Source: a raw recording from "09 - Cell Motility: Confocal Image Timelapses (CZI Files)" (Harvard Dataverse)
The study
Live cells carrying a constitutive red reporter were imaged hourly in hydrogels (3D culture inferred) under three conditions: Control, Stiff and CondMed (inferred: untreated, gel stiffening, conditioned medium). Each had three gels and three fields per gel, in four sessions. Species, cell type and gel composition are not stated.

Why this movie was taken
It is one recording of many made to track cell motility, not chosen for what it shows: Stiff, gel 2, field 3. Both panels show one 639 µm field (confocal, 10x/0.30). Left, grey: red reporter, maximum projection of 27 planes (nominal step 5.67 µm), so depth is lost. Right: the same signal in red over one middle brightfield plane, used by the authors to track gel drift. There are 9 frames, 1 h apart, labelled hours 37-45 (file clocks suggest about 2 h later); hour 0 and treatment timing and dose are unknown. Bright parts saturate. Drift is uncorrected: motion shared by the whole field is gel or stage drift, and cells may brighten or fade by changing depth. Large round brightfield outlines are unidentified.

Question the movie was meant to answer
Do the cells move or change shape over these 8 h, once motion shared by the whole field is discounted?

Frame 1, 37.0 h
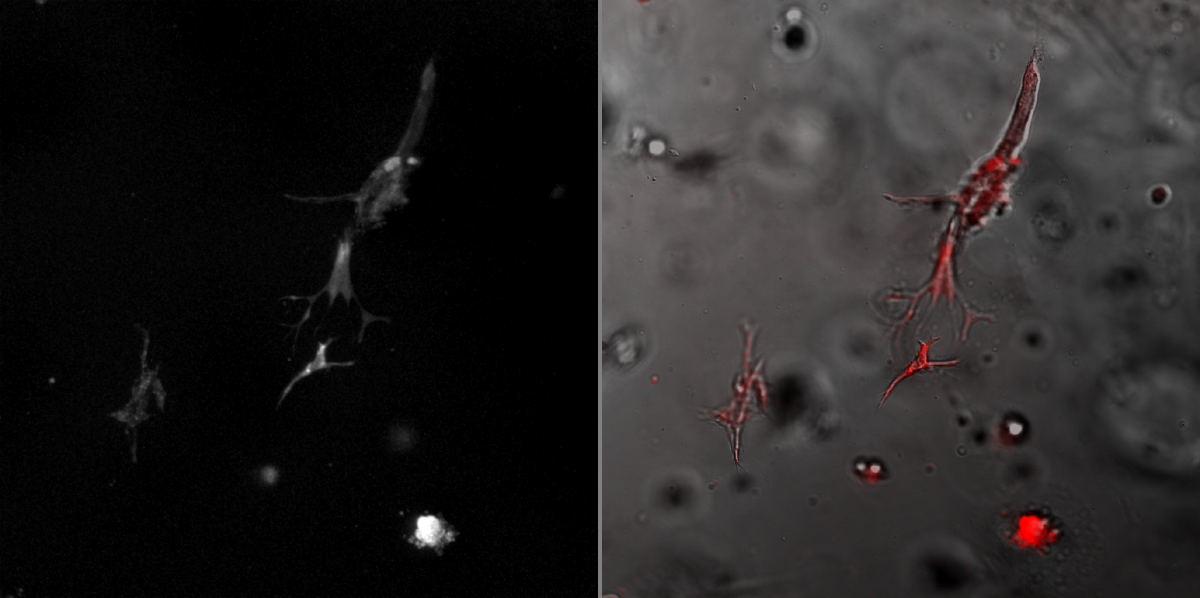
Several reporter-expressing cells are anchored in the gel and have reached into it with long processes. In other 3D cultures, cells like these move by extending actin-driven protrusions, gripping the matrix through integrins and pulling the body forward with myosin. A dense or stiff gel can slow them unless they degrade or deform it. The movie asks whether these cells, in the Stiff condition, move or reshape over 8 h beyond any shift shared with the gel.

The largest structure spans roughly 320 µm, probably several cells in a chain: a smooth tapered process at one end, a knobbly granular middle with a thin side process, and a trunk that splits into fine branches. Such branching suggests probing of the matrix at several points. Just beyond the branch tips lies a smaller, brighter cell with three processes, and farther off a dimmer star-shaped cell or pair extends spikes in several directions.

Not every cell is spread. The brightest object is a compact, lumpy mass with a granular fringe, which could be a dying cell, a clump or debris; a few small round bodies carry weaker signal. The elongated shapes show that cells have spread in this gel, but one frame cannot say whether they are still moving.

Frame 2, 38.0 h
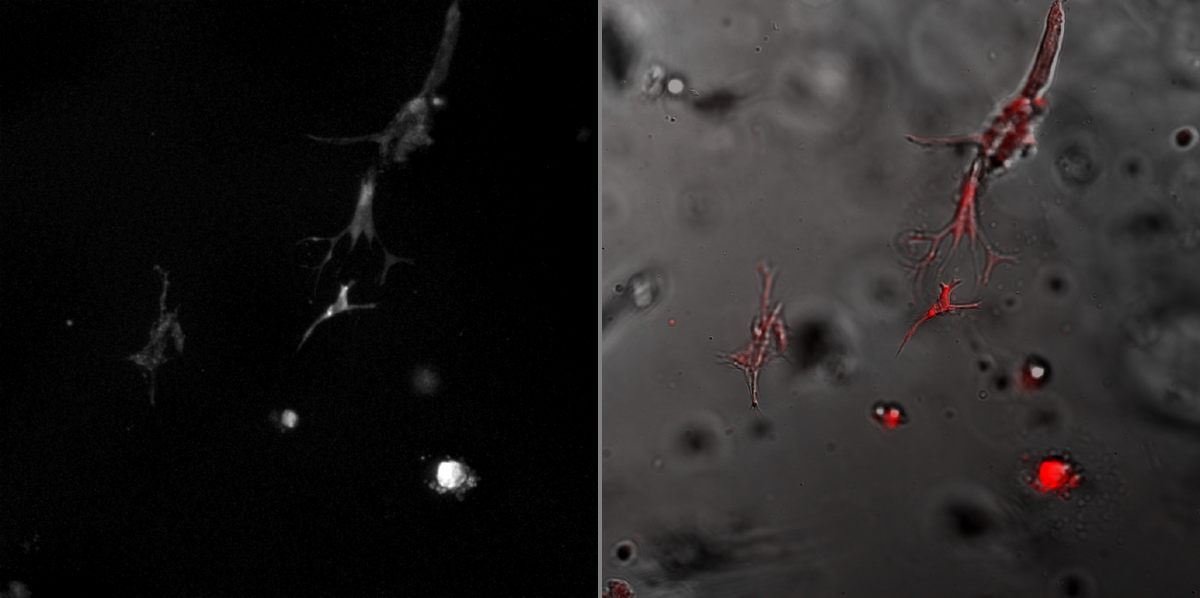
The cells held their places in the gel over this hour, and almost all of the apparent travel belongs to the gel or stage. The chain, the three-process cell, the star-shaped cell and the compact mass all shifted by about 63-69 µm in the same direction, as did the unlabelled bodies in brightfield. Their spacing nearly all widened, by up to about 5 µm between the most distant ones. Cells and inert bodies spread apart alike, by roughly 1.4%, so the gel is probably stretching or swelling slightly as it shifts and the cells are carried with it.

The spread cells also kept their architecture. The fine branches at the end of the chain have the same forks, including a webbed, triangular one on the side arm, and the small cell beyond them still has its three processes at much the same lengths and angles. These protrusions probably rest on stable adhesions, with any extension and retraction too small or too brief to catch at hourly sampling. Confinement by a stiff gel could explain this, but so could naturally sedentary cells.

A small round body looks brighter and sharper, and one bright spot in the chain's granular middle has dimmed; a depth shift could explain both.

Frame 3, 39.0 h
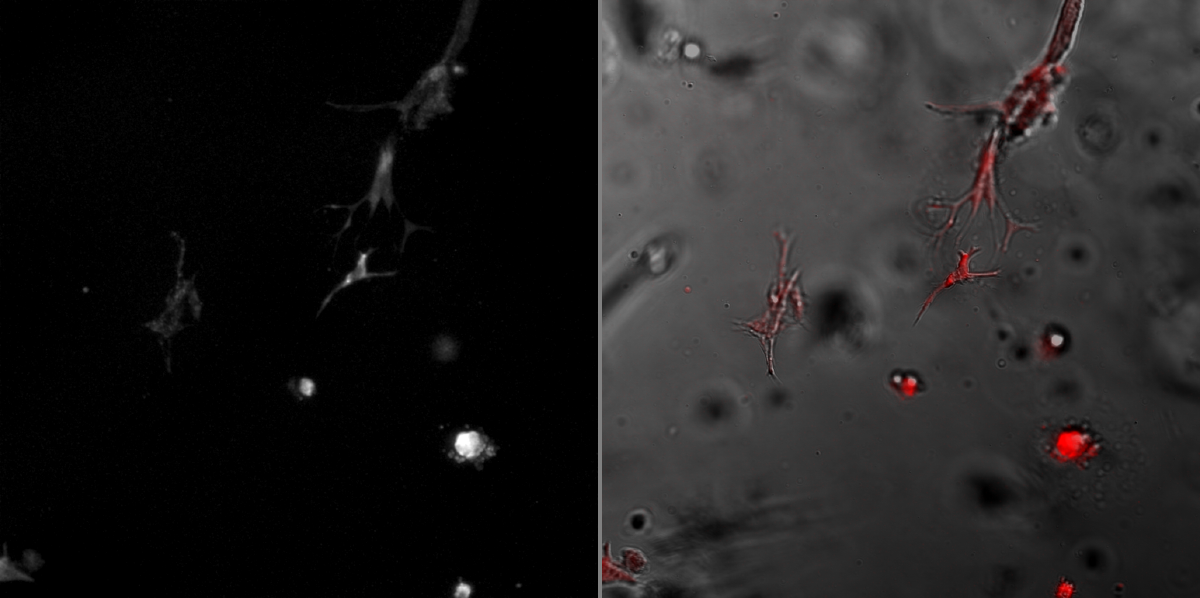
The spread cells stayed put for a second hour. The chain, the three-process cell, the star-shaped cell, the round bodies and the unlabelled brightfield bodies all moved together by about 40 µm, less than the previous hour. Once that shared shift is removed, only differences of a few micrometres remain, and they again look like a small shared stretch of the gel rather than migration. A spread cell coming further into view at the field's lower corner, and a labelled body at its lower edge, were uncovered by the drift.

The main protrusions kept their layout: the chain's trunk has the same major forks, and the small cell has three processes of similar length, including the fine tip on its short process, which was there from the start. Only the finest twigs look different. A hooked twig at the end of one arm, clear at 38 h, has almost gone from the reporter signal, more than the slight overall dimming would explain, so it is probably withdrawing or being pulled straight. Long-lived adhesions remain the likely reason the larger arms persist, though stiffness cannot be credited without the control.

The compact mass kept much the same granular fringe, which gives no clear sign of vigorous blebbing and probably fits a quiescent or already dead remnant.

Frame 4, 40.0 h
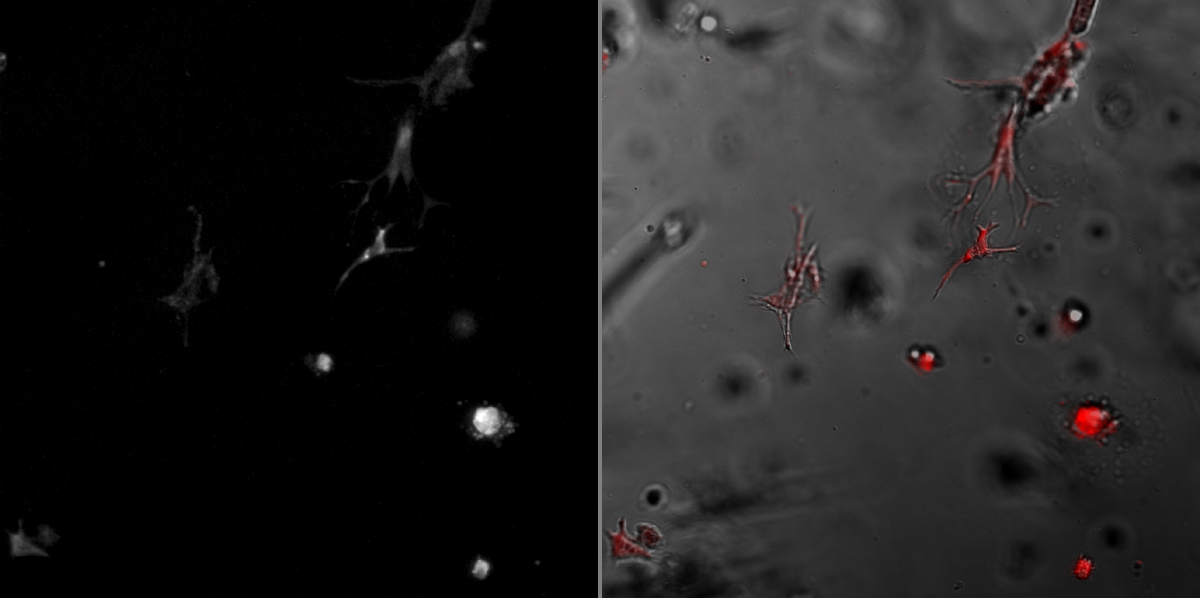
The cells stayed locked to the surrounding gel for a third hour, with no detectable migration of any cell body. The chain, three-process cell, star-shaped cell and rounded bodies shared a drift of about 32-33 µm, slower again than the hour before, and their spacing changed by no more than about 3 µm.

The larger protrusions also persisted: the small cell's three processes kept their lengths and angles, and the chain's trunk its main forks. The chain's finest membrane, however, is being reworked. The triangular web at the fork of one side arm covers about a fifth less area than an hour ago even after allowing for the overall dimming, and the hooked twig on the opposite side can no longer be made out. Webs like this probably shrink when the cell withdraws membrane, or when tension pulls it out between arms whose tips are still anchored.

The compact mass kept even individual grains in its fringe, including an isolated one at its edge. Active blebs usually come and go within minutes, so this favours stable fragments or vesicles around a quiescent or dead body.

Drift has brought the corner cell more fully into view: a short-spiked, spread cell beside a dimmer granular body.

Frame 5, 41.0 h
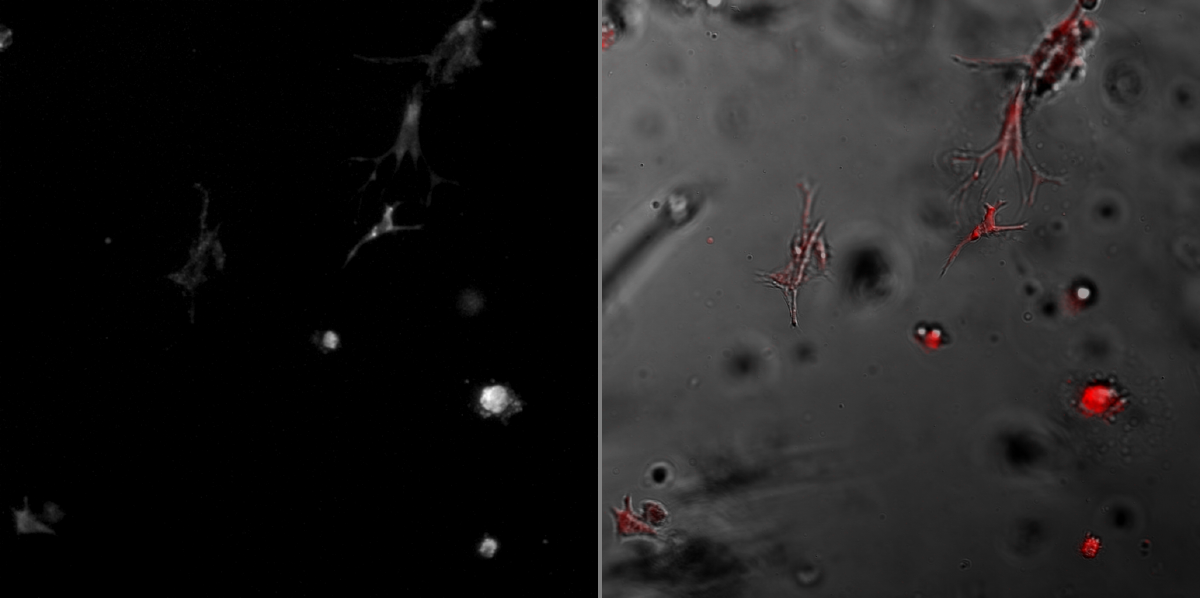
The cells did not visibly migrate for a fourth hour and were carried passively with the gel. The chain, three-process cell, star-shaped cell, compact mass and round bodies all shifted about 24-26 µm in the same direction, alongside the unlabelled bodies. The shared drift has now slowed each hour, from about 65 µm, which fits a gel or stage settling rather than coordinated cell movement. Spacing has widened along with it: the star-shaped cell and compact mass are now about 11 µm farther apart than at 37 h. Inert round bodies spread in the same proportion, about 3%, so this is probably slight gel swelling or stretch, not crawling.

The chain's side process, the small cell's three arms and the star-shaped cell's spikes all persisted. The web at the fork of the chain's side arm has thinned a little more, while the tips beyond it have not moved in the gel, so this looks like local withdrawal of membrane between anchored ends rather than retraction of an arm.

The corner cell, now followed for an hour, kept its short spikes and its place beside its granular neighbour. The compact mass again retained its fringe and isolated grain, adding to the case for an inactive body.

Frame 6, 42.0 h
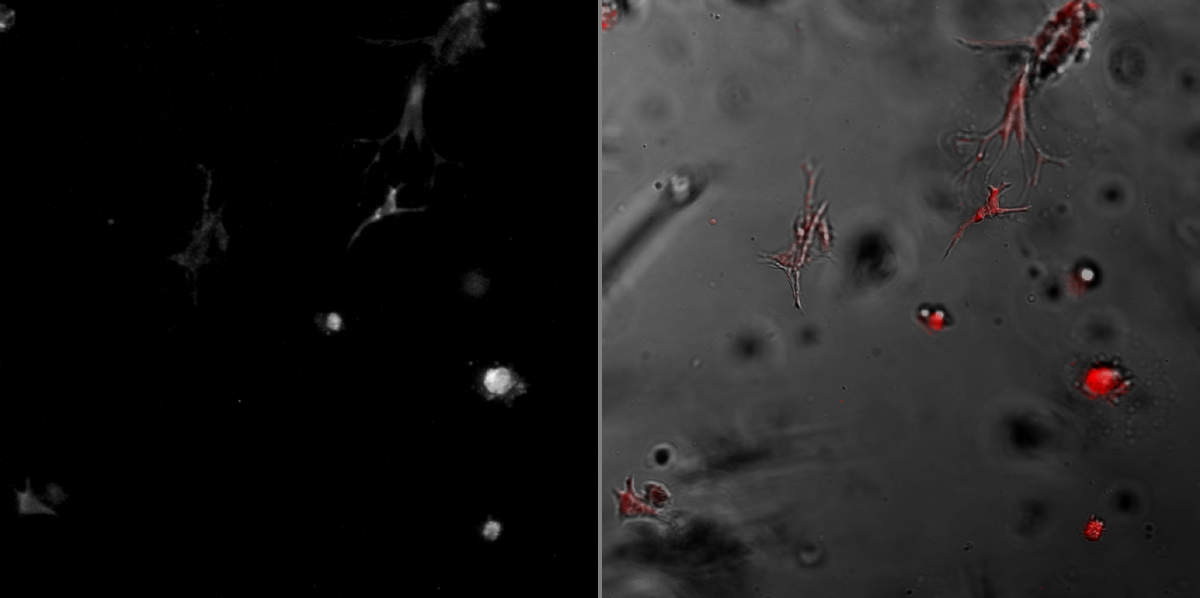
The cell bodies again stayed fixed in the gel, making five hours without detectable migration, but one of the chain's forks is now changing shape. The three-process cell, star-shaped cell, corner cell and compact mass, along with the unlabelled bodies, all shifted about 20 µm in the same direction, a little less than last hour.

At the chain's webbed side arm, the angle between the two outer branches has started to slide toward the trunk: the base of the outer branch swung about 3 µm in an hour relative to neighbouring gel granules, while its tip stayed put. The web between them keeps shrinking. A branch that straightens while its end holds still is probably under tension and gripping mainly at its tip. In cultured dermal fibroblasts, adhesion protein is concentrated at protrusion tips in this way (PMC3857815).

The chain's outer twigs look fainter in reporter signal, but so do its trunk, the other spread cells and the background, so this is an imaging change and not retraction.

The compact mass kept its isolated grain at the same distance, again with no sign of active blebbing. Drift has carried the chain's far end out of view, so that end can no longer be judged.

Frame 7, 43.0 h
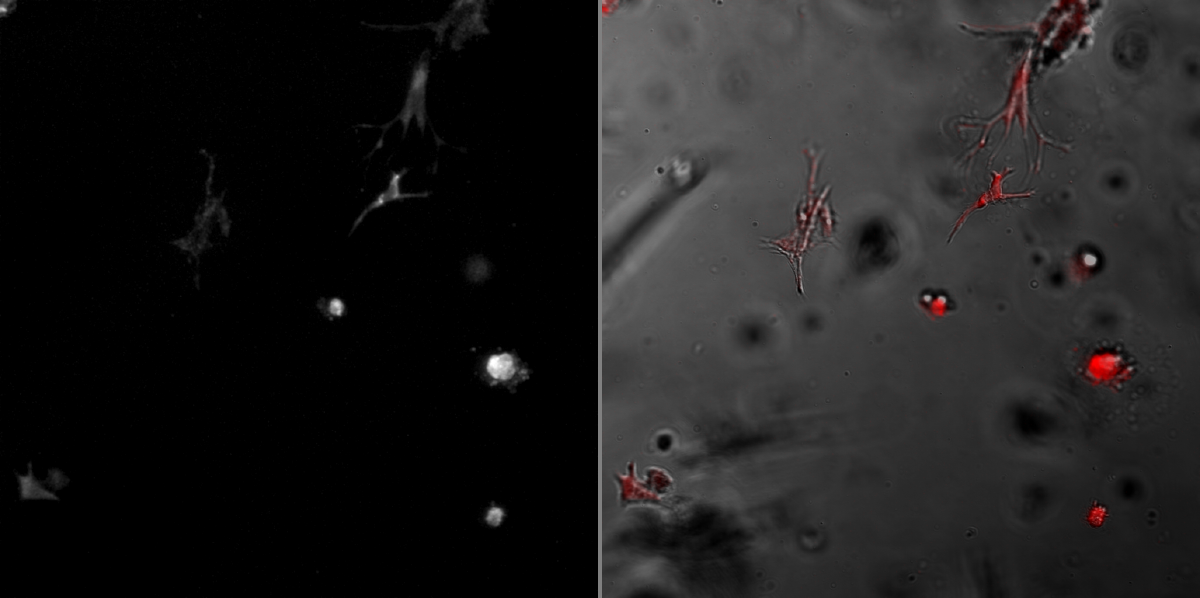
The cells held their positions for a sixth hour, carried passively with no detectable migration, while the chain's fork went on rearranging. The small three-process cell, star-shaped cell, corner cell, compact mass and unlabelled bodies shared a shift of about 15-16 µm in the same direction, down from about 20 µm, and their spacing is unchanged within about a micrometre.

On the chain's side arm, the base of the outer branch swung another 2-3 µm toward the trunk and the fork now sits almost at the bend where it had lain several micrometres beyond. The outer tip still has not moved in the gel, so the branch now runs nearly straight. In neurites, a branch point shifts and its angles readjust when the tensions in the three segments stop balancing (PMC5478281). A similar rebalancing is probable here, perhaps after an adhesion at the fork let go, but no force or adhesion was recorded.

The corner cell gives a close check that other cells stayed still: its upright spike, its side spike and its contact with the granular neighbour all match the previous hour. The small cell's three arms persist too. The compact mass keeps its fringe and isolated grain, consistent with an inactive body. More of the chain's granular middle is being carried out of view, so only its branched end can still be followed well.

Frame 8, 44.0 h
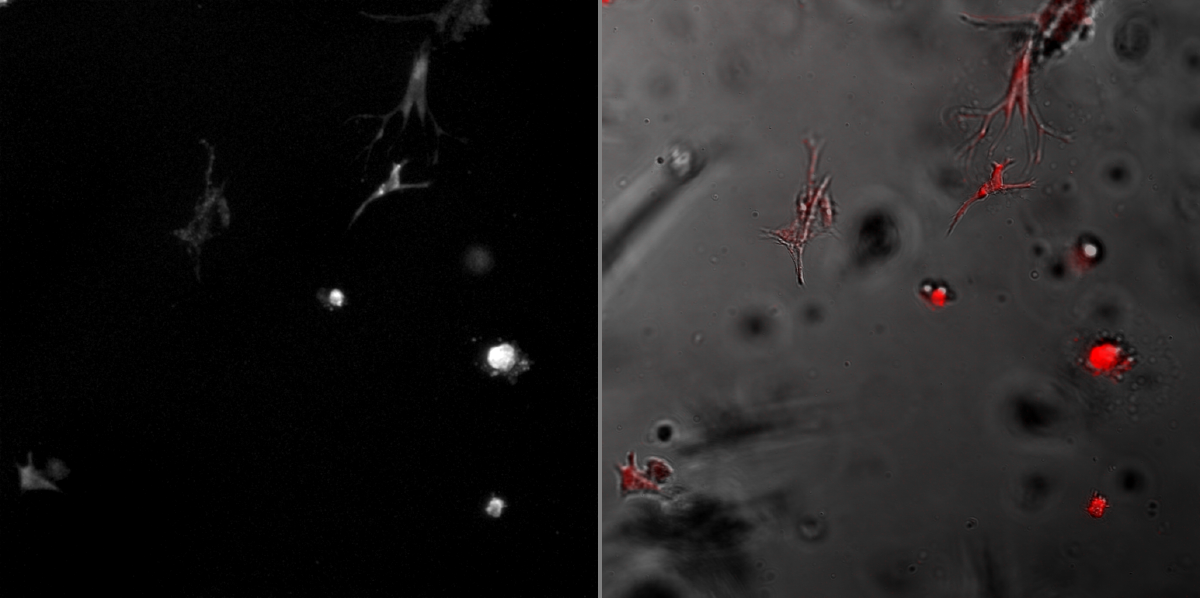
The cells stayed anchored for a seventh hour and again rode with the gel. The compact mass, round bodies, three-process cell, star-shaped cell, corner cell and unlabelled bodies all shifted about 10 µm in the same direction, down from 15-16 µm. Their spacing held to within about a micrometre, so even with slower drift, no slow migration has emerged from beneath it.

The side arm's fork, which slid toward the trunk over the last two hours, barely moved in this one. The cleft between the trunk's two main prongs cut deeper instead, by about 3 µm, leaving the prongs longer and more separate. Both changes draw membrane back from the angle of a fork while the arms beyond stay in place, so the chain's branched end is probably pulling itself into straighter, thinner arms rather than advancing or withdrawing.

The chain's outer twigs are clearer in reporter signal than an hour ago. The trunk, the other cells and the background brightened with them, so this is an imaging change; the twigs have not regrown and reporter expression need not have risen.

The corner cell kept its spikes and its granular neighbour, and the mass its isolated grain. Their shapes probably remain held by long-lived adhesions.

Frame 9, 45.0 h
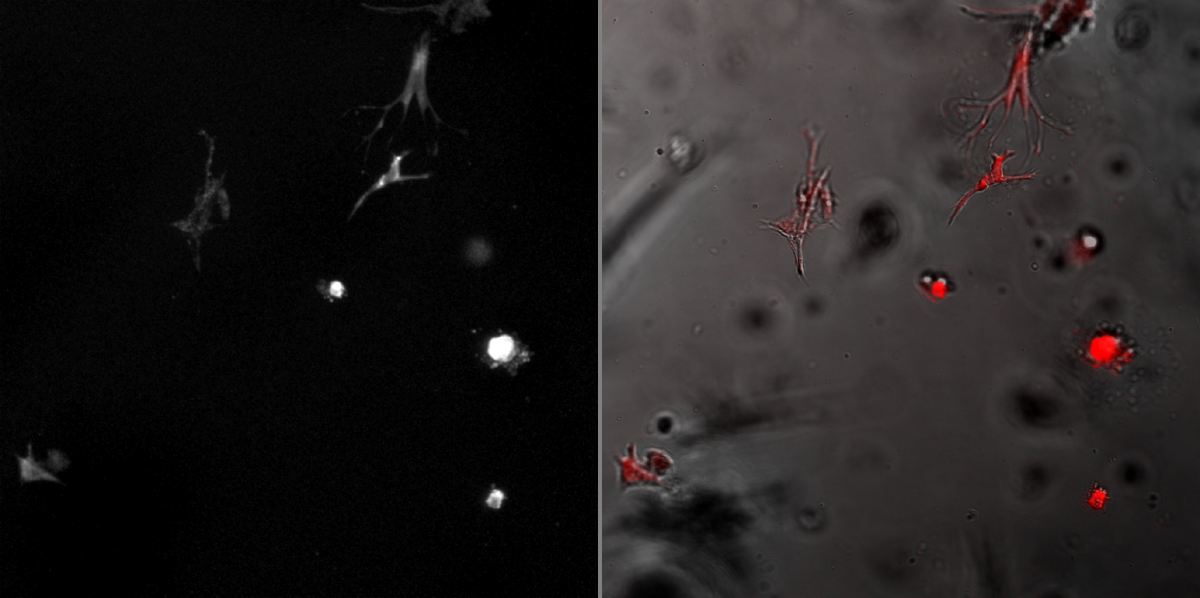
The cells finish the recording without detectable migration over eight hours, although one of them has reshaped its finest branches. The compact mass, round bodies, three-process cell, star-shaped cell, corner cell and unlabelled bodies all moved about 9 µm together, barely less than last hour, so the gel or stage drift is levelling off, not stopping.

The three-process cell kept its arms, the corner cell its spikes and granular neighbour, and the mass its isolated grain. At the chain's side fork, little of the reporter-filled web is left, under a fifth of its area at 37 h, and the outer branch now slopes straight from the bend to a tip that has not moved. The mass, round bodies and spread cells look brighter again, but so does the background, so an imaging change remains likelier than rising expression.

After allowing for the gel's slight stretch, about 4% over the movie, the tracked cells and bodies hold their places to within about 2-3 µm. Durable adhesions at the ends of the arms probably keep them there, and the straightening branch suggests that at least the chain's arms are under tension. Movement in depth and brief tip activity remain untested, and whether stiffness causes this immobility needs the control gels.

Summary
Reporter-expressing cells are embedded in a gel, some spread through long branched processes and others compact. In other 3D cultures, such processes grip the matrix through integrins, and cells move when actin protrusion, adhesion release and myosin contraction are coordinated. Here the spread cells kept their positions and main arms from 37 to 45 h. The small cell kept its three arms and the star-shaped cell its spikes. The corner cell, which drift brought into view by 39 h, kept its spikes and its granular neighbour.

The chain's branched end did change. At one side fork the triangular web shrank from about 190 to 35 µm². The base of the outer branch swung about 8 µm toward the trunk, mostly between 41 and 43 h, while its tip stayed fixed in the gel. The cleft between the trunk's two prongs deepened by roughly 10 µm, and a fine hooked twig disappeared by 40 h. These arms are probably under tension and anchored mainly at their ends, but neither force nor adhesion was measured.

The gel or stage carried everything together, by about 65 µm in the first hour and about 9 µm in the last, and took the chain's far end out of view. The fading and return of the reporter signal (lowest at 42 h) affected all tracked cells and the background, so it was an imaging change. The compact mass kept its fringe and isolated grain, so it is probably inactive.

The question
Once shared motion is discounted, I see no migration of any cell body, but there is local shape change in the chain's fine branches. The 37, 41, 43 and 45 h frames show the fork best.

The star-shaped cell and compact mass separated by about 14 µm, mostly by 41 h. Inert round bodies spread apart in much the same proportion, about 4%, and allowing for this leaves every tracked object within 2-3 µm of its place, favouring gel strain over crawling.

The answer is partial: clear for lateral movement larger than this and for remodelling of branches in view, but not for depth movement or brief tip activity. It cannot show that stiffness caused the immobility. Hourly frames can catch larger changes: in one control field, a cell withdrew a branched process of about 80 µm between 40 and 43 h and extended a new one by 45 h. One such cell is not a comparison of conditions.

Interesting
1. The side fork slid while the tip beyond it held. In neurites, branch points shift when the tensions in their three segments stop balancing (PMC5478281), and the same could happen here after an adhesion at the fork let go. Membrane withdrawal without extra tension is the alternative. The movement is clear, its cause is not. Cutting one outer branch with a laser while imaging an adhesion marker such as vinculin would separate them: a taut fork should recoil.

2. The chain's fine branches end close to the three-process cell, and this arrangement lasted 8 h. This could be a stable contact, mutual avoidance or chance. I am unsure they touch, because projection hides depth. High-resolution 3D imaging with membrane and junction markers would test this.

3. Fine unlabelled granules surround the compact mass in brightfield well beyond its reporter-bright core and remain around it to 45 h. They could be trapped death fragments, vesicles or altered matrix. Viability and caspase dyes, annexin V and a matrix label would separate these options.

4. The gel appears to expand by about 4% as its drift slows. A second Stiff gel also drifted and expanded early on, while two control fields drifted far less and did not expand. This could be relaxation, swelling or cell traction; so few fields cannot tie it to stiffening, and out-of-focus bodies move somewhat differently. Embedded fluorescent beads, tracked in 3D before and after myosin inhibition and in cell-free gels, would distinguish passive strain from cell pulling.

